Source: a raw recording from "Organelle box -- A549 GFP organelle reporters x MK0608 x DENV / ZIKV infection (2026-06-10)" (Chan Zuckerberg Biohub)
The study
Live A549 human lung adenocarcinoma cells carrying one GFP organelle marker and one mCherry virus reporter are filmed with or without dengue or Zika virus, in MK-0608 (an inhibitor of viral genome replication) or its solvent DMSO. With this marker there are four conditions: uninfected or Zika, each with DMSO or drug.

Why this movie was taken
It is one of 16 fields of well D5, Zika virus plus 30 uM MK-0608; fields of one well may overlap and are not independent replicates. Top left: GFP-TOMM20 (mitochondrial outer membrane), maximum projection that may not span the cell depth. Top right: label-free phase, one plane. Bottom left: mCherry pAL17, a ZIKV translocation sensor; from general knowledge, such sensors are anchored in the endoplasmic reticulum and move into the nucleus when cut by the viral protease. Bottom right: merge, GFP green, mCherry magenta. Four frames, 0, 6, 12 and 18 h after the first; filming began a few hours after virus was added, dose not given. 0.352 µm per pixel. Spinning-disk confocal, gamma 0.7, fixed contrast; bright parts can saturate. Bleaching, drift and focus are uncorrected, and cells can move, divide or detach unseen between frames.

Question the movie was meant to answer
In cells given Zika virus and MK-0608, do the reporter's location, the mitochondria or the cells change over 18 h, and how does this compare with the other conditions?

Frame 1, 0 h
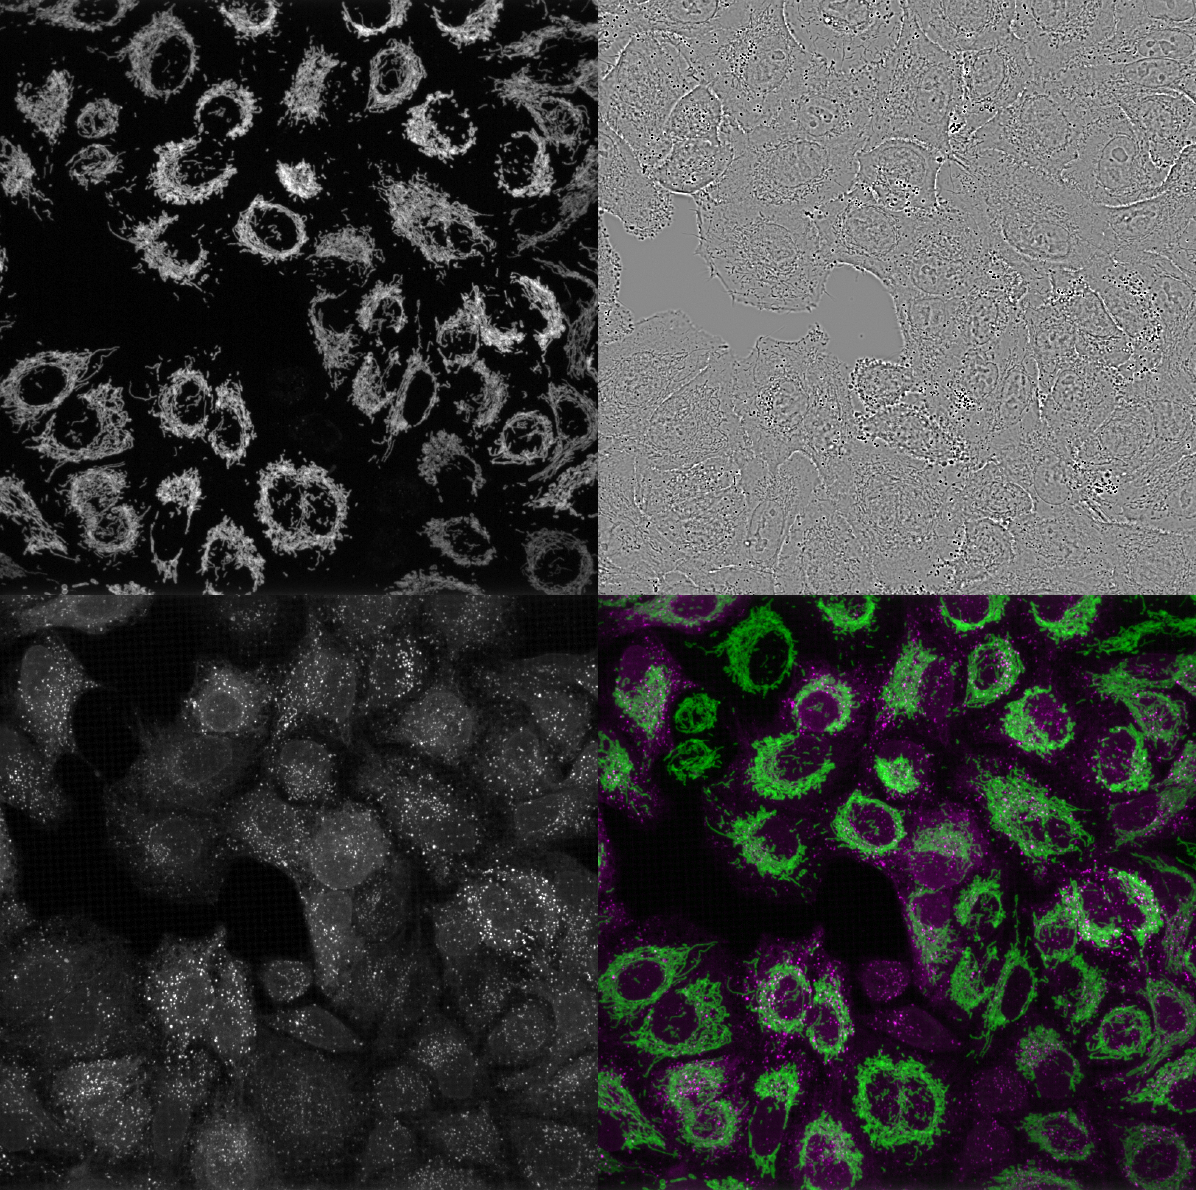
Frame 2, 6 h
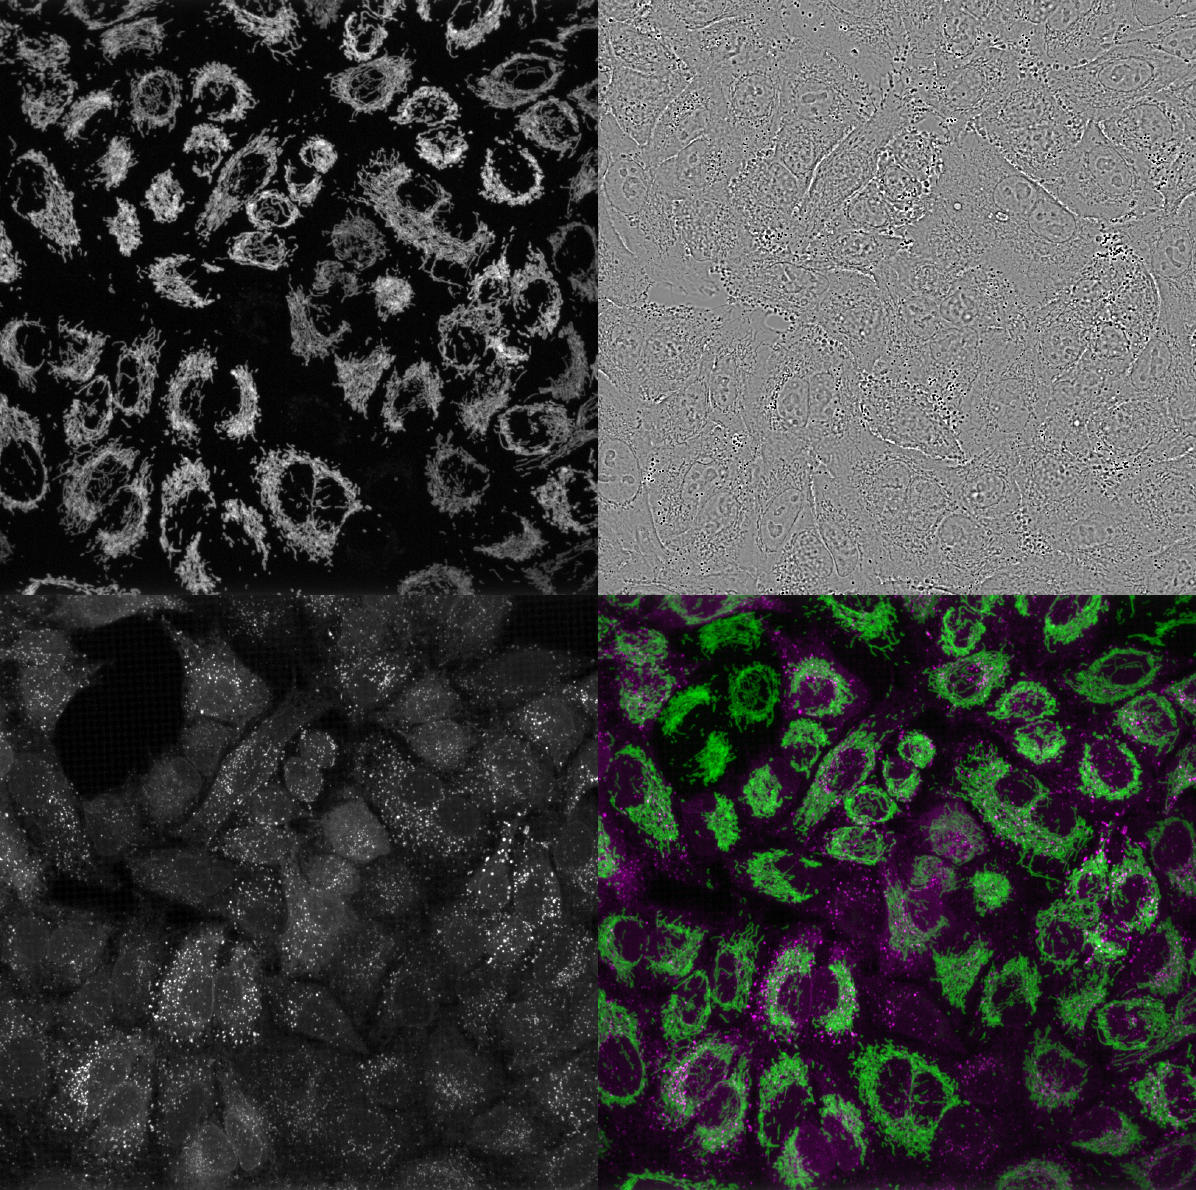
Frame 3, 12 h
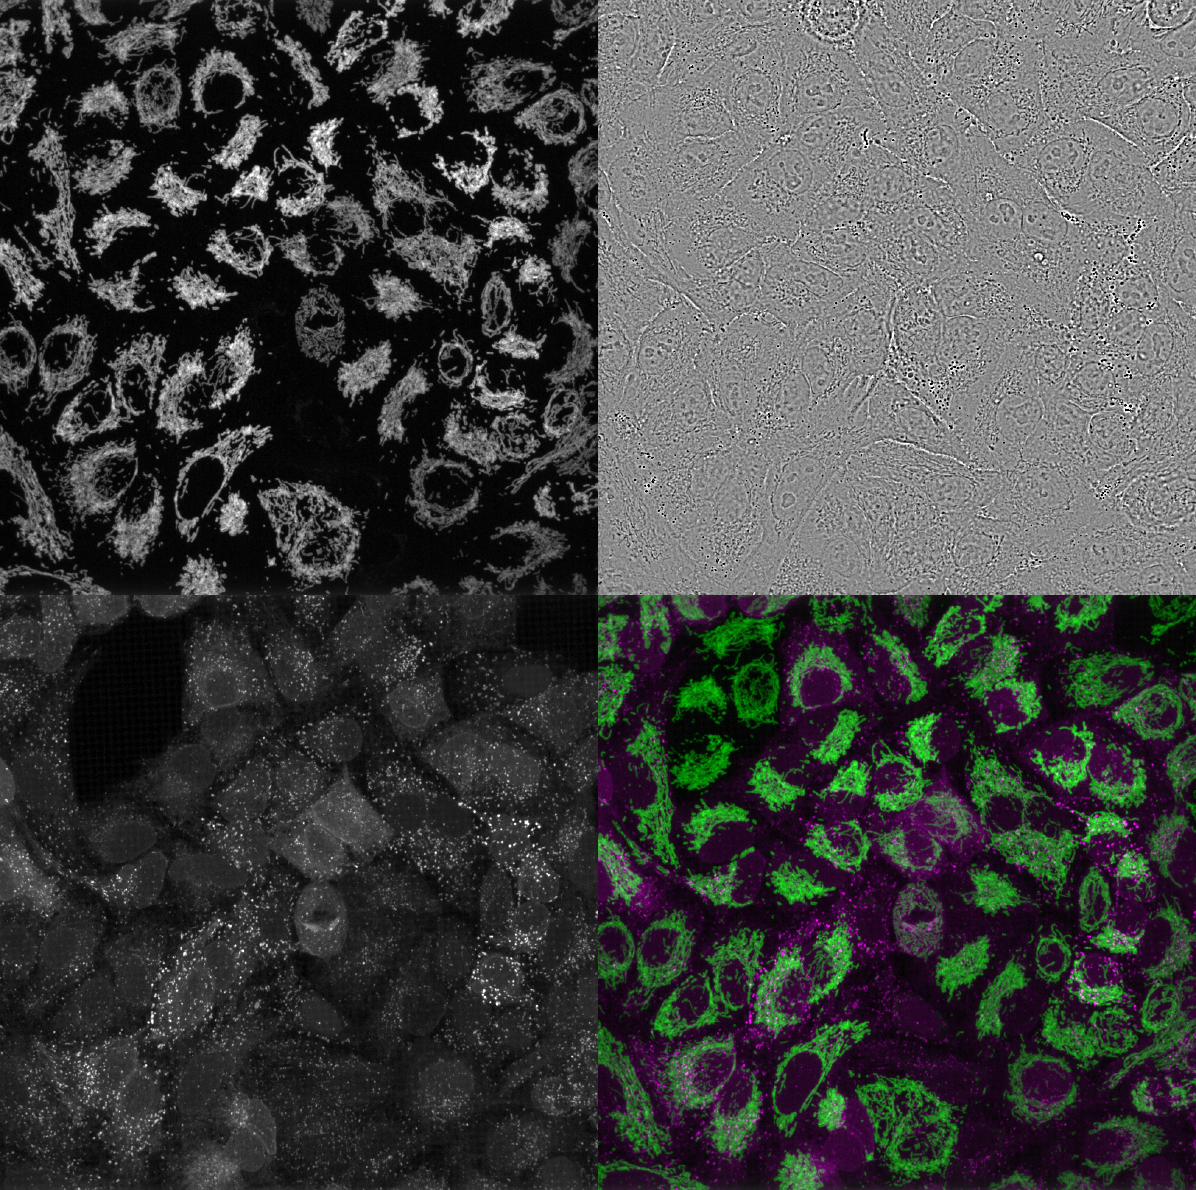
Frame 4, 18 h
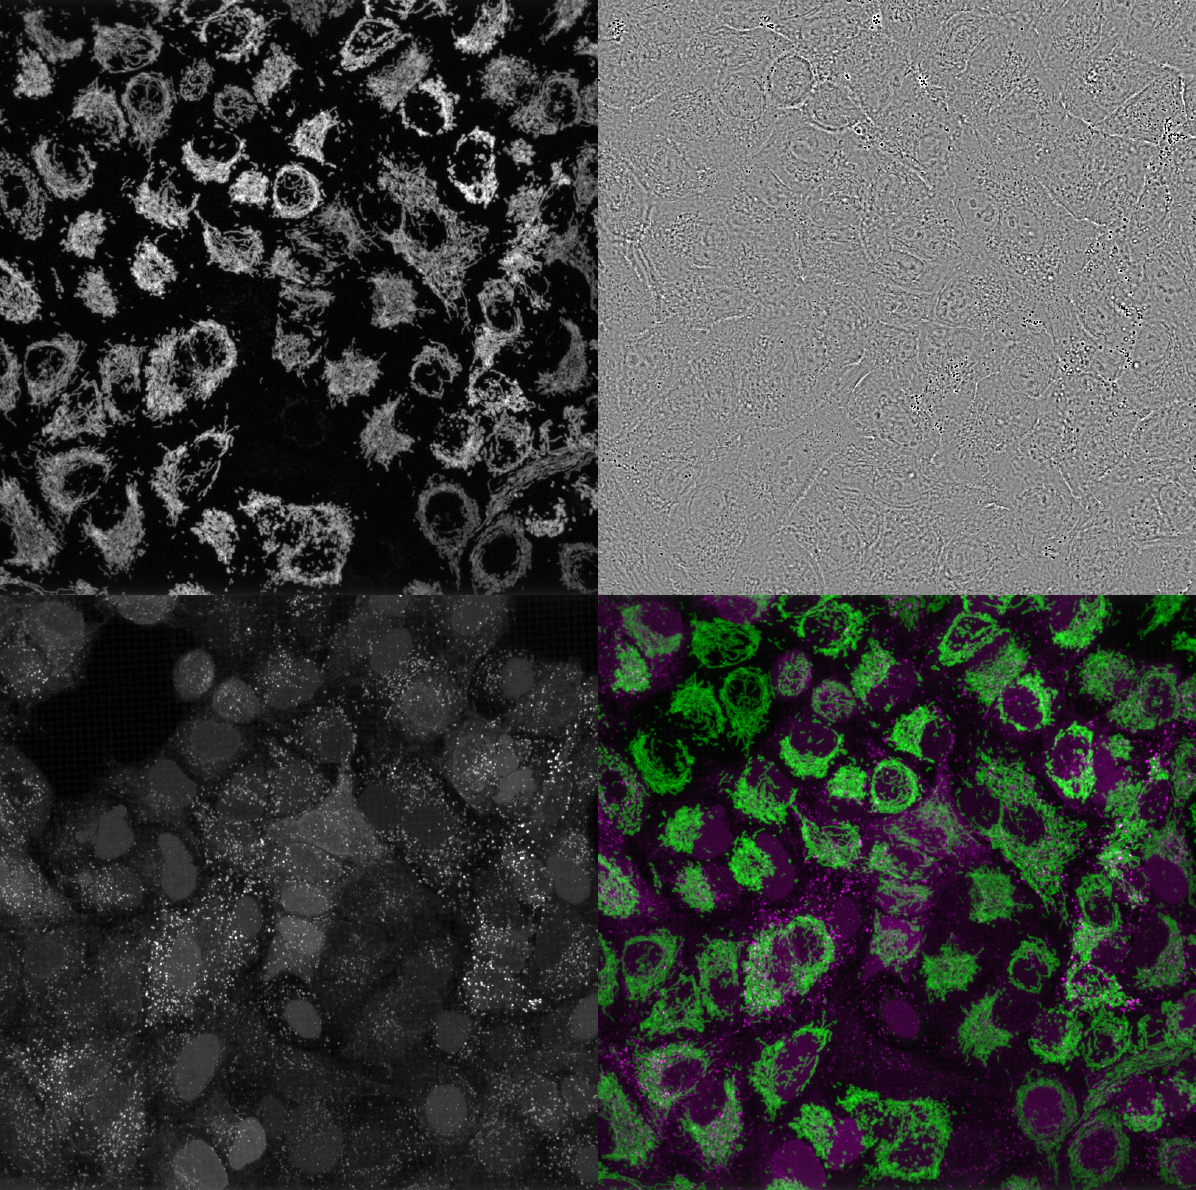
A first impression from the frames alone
Virus-dependent nuclear entry of the sensor appears late and unevenly despite 30 uM MK-0608. Seen: smooth nuclear sensor discs are few at 0-6 h, more frequent at 12 h and common at 18 h, while many neighbours stay unshifted. By the earlier comparison counts, untreated Zika rises sooner and brighter, and uninfected drug-treated fields do not rise. Known: MK-0608 blocks RNA copying, not translation of incoming genomes or the protease. Inference: either incoming genomes supply enough protease for slow, cumulative cleavage, or the block leaks in some cells. If the first is right, the sensor reports viral entry and translation as well as replication, which changes how drug effects should be read from it.

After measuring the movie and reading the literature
Zika sensor still switches on late despite drug
In two fields of one well of Zika-infected cells given a drug against virus copying, the infection sensor still entered a number of nuclei, roughly 6 to 12 hours later than in the one untreated infected field checked; the likely but untested reason is that the drug slows virus copying without stopping it.

What cannot be tested here comes first: the record holds no viral RNA, no NS3, no drug schedule and one well per condition. Cause is therefore inferred.

The sensor is thought to sit on the endoplasmic reticulum until the viral protease frees it to enter the nucleus (general knowledge). In Zika-infected A549 cells given 30 uM MK-0608 it does enter nuclei, late and in only some cells. The observation stands in 2 of 2 drug-treated fields.

Smooth discs at least 1.8-fold above their surroundings number 0, 0, 2, 8 and 0, 0, 5, 11 over the four frames with drug, against 0, 6, 17, 15 in the one DMSO field and at most 2 in any of 12 uninfected frames. Changing filters hardly alters this; dropping the rule that discs lie in a mitochondrial gap raises uninfected calls to as many as 5 and narrows the contrast without removing it. Five of five followed drug-treated nuclei brightened; none of four in uninfected drug-treated fields did so comparably. Projection or overlap could hide weak early signal but would not produce discs only in infected fields. With frames 6 h apart the delay is roughly 6-12 h.

The reader offered two causes: protease from incoming genomes, or a leaking block. The time course favours the second. All five followed nuclei gained more between 12 and 18 h than between 6 and 12 h, and the three seen from the start were flat for the first 6 h. Two DMSO nuclei are also nearly flat at first and then rise sooner, so the drug looks like a delay of a similar course. In a replication-dead yellow fever virus, product from incoming genomes plateaus by 7 h; a fixed early pool should cut sensor steadily from the outset. This is weak: the nuclei were picked for being bright at 18 h, and virus and reporter differ.

Pharmacology mostly agrees. Most Vero EC50 values against Zika are 6-20 uM, with a 1.7 log10 RNA drop at 22 uM; against this, one plaque assay gave 1.3 uM. The nearest opened paper, PMC6300258, tested 10, 30 and 90 uM in human liver-like cells and found replication not completely inhibited. A related sensor accumulates in nuclei from about 8 h after dengue infection, though linearly.

I conclude that this is probably (about 70%) delayed, patchy sensor activation under a partial block: a new single-cell example of known incomplete inhibition. Entry-and-translation reporting remains possible (about 13%). NS3 staining with strand-specific RNA, or more drug, would decide.

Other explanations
1. Incoming genomes alone make enough protease (RNA synthesis fully blocked): about 14%. For: incoming yellow fever genomes are translated even under a replication inhibitor, and the product persists for 24 h, so slow cumulative cutting is possible. Against: that product plateaus by 7 h, which predicts a steady rise from the start, while 3 of 3 nuclei followed from 0 h changed by only -4 to +6 in the first 6 h. Selection for late brightness and a nonlinear sensor weaken this test. Untested.
2. Drug added after copying had begun: about 8%. Schedule not given.
3. Virus-induced nuclear-pore damage or dying cells rather than cutting: about 5%. Uninfected controls cannot exclude it; followed cells look intact.
4. Drug, time or crowding alone: about 2%. 0 of 4 followed uninfected drug-treated nuclei rise comparably, 2 of 2 such fields lack discs by eye.
5. Projection, focus, bleaching or display: about 1%. GFP is described as a maximum projection; the reporter's projection is not stated. Overlap of cytoplasm can hide a weak early nuclear signal and so exaggerate lateness, but cannot make smooth discs only in infected fields. Contrast is fixed; saturated pixels at most 0.09%. Only 4 frames: the delay is known to about 6 h.
Uneven drug uptake or virus input may explain patchiness within any of these; not tested.

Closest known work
Nearest: PMC6300258 (passages read): same compound (7DMA = MK-0608) at 10, 30 and 90 uM on Zika in human hepatocyte-like and Huh7 cells; inhibition dose-dependent but incomplete. Differs: bulk viral RNA over days. Left as new: a live, single-cell, patchy and delayed protease-sensor signal in A549.
PMC4862633 (passages read): EC50 in Vero, partial RNA reduction at 22 uM and more at 45 uM and above, Zika RNA onset 10-12 h. Bulk, not sensor.
PMC9640912 (passages read): similar ER-anchored, nuclear-targeted protease reporter; dengue, U2OS, start about 8 h and half-maximum about 14 h, rise linear, none in mock. No replication inhibitor in passages read.
PMC7157815 (passages read): incoming yellow fever genome translation, plateau by 7 h, insensitive to a replication inhibitor; luciferase, not a sensor.
PMC5697845 (opening only; not opened): dengue protease-activated Cre sensor.

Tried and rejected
A first detector without the mitochondria rule scored whole cells beside gaps and did not separate conditions; discarded. A threshold of 1.3 also gives many calls in uninfected fields (5-12 per frame), so 1.8 and 2.2 are used. Variants in a check include some with uninfected false calls, reported above. Automatic tracking was not attempted at 6 h spacing; 5 drug-treated, 2 DMSO and 4 uninfected nuclei were followed by hand. Searches found no test of such a sensor under a replication inhibitor; the last search was refused, so absence from print is weakly tested.

